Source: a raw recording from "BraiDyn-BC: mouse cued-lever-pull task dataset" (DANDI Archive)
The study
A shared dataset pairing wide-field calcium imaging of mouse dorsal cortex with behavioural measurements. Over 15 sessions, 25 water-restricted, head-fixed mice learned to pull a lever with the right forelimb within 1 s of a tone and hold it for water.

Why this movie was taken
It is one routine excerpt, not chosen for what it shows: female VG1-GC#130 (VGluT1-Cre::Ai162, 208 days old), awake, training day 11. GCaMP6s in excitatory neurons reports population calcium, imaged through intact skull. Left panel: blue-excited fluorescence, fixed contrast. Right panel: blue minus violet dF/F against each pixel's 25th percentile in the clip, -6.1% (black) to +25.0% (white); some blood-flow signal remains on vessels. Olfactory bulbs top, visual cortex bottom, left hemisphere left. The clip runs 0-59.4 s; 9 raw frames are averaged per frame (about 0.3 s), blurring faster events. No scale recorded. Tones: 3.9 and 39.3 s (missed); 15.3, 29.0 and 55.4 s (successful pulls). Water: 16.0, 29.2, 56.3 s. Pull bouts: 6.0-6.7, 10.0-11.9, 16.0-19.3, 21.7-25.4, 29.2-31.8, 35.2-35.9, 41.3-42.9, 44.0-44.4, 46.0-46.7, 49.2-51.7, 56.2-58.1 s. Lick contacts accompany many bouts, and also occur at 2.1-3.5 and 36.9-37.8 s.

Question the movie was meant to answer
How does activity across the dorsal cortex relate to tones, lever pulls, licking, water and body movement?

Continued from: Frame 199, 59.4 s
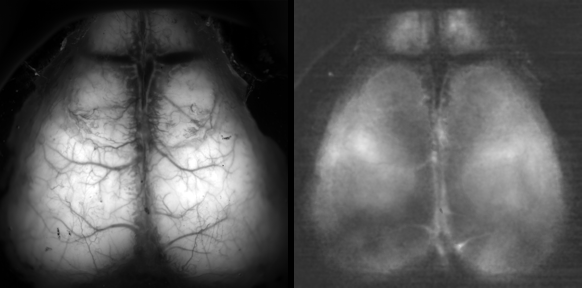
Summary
Excitatory neurons of the dorsal cortex work as coupled regional networks, probably synchronised by callosal, thalamic and neuromodulatory input. GCaMP6s reports their pooled calcium with slow decay. Limb maps, visual cortex and bulbs are active at 0.0 s. During many pulls, frontolateral and limb-map activity rises in both hemispheres, and limb maps often outlast frontal cortex (10.8-12.0, 22.8, 42.0-43.2 s). Left-weighted forelimb foci emerge at 15.3-16.2 and 29.4-30.3 s, but also without a logged pull, during licking, at 33.0 and 59.4 s. Deep lows follow some bouts (13.2, 20.7-21.3, 27.9, 48.0, 53.1 s), though one at 39.3 s follows licking. Medial frontal and retrosplenial cortex sometimes oppose the limb maps (8.7, 40.2 s), mostly when the mouse is still. Sudden bilateral bursts with a frontal emphasis interrupt this cycle (1.8-2.1, 14.7, 21.6, 45.6-45.9, 48.9 s), each at or just before the start of a lick bout. Bulb activity often starts later and outlasts cortex. At 48.6 s, visual cortex activates while sensorimotor cortex is low.

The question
The movie answers this partly. Body movement is the closest match: across 2-s averages, load-sensor movement correlates with limb-map and frontolateral activity (r about 0.86) and much less with medial frontal and retrosplenial cortex (r about 0.35-0.4). Pulls go with bilateral sensorimotor activity, shown at 10.8, 22.8 and 42.0 s; a left forelimb contribution is clearest at 15.3-16.2 and 29.4-30.3 s, but is inconsistent and not pull-specific. Frontal bursts begin just before or with licking in five of twelve lick bouts; other bouts, such as 36.9-37.8 s, bring broad activity with a visual emphasis instead. No distinct tone response is resolved: auditory cortex lies at the edge, and low states surround both the missed 39.3 s tone and the successful 55.4 s tone. Water coincides with pulling and licking, so reward cannot be separated. Five tones in one mouse cannot establish general relationships.

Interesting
1. All five frontal bursts (1.8, 14.7, 21.6, 45.6-45.9, 48.9 s) come within about half a second of a lick onset, three with pulls. In a day-4 clip of the same mouse, four of four comparable jumps do too, but neither of two on day 7. Lick or movement preparation, or arousal, therefore seems likelier than interictal-like discharge (PMC5604087), which needs electrical recording to exclude. I am confident of the bursts and their timing, less of their cause. Unaveraged frames, video and pupil tracking would separate these.

2. Posterior visual activity appears shortly before several bursts: a left patch at 1.2-1.5 s, rims at 14.4 s, and a right arc with a left patch at 44.4 and 48.6 s. It may mark a network state leading to bursts, or unrelated visual input. Confidence is low, since visual patches also occur without bursts. Burst-triggered averages across sessions, eye tracking and recording in darkness could test it.

3. Bulb activity is often delayed and outlasts cortical activity (26.7, 47.1-47.4, 52.5 s), following the limb maps by about 0.6 s on average, which suggests separate, sniffing-related drive. Confidence in the separation is moderate, but low for sniffing; nasal airflow recording and odour control would test it.

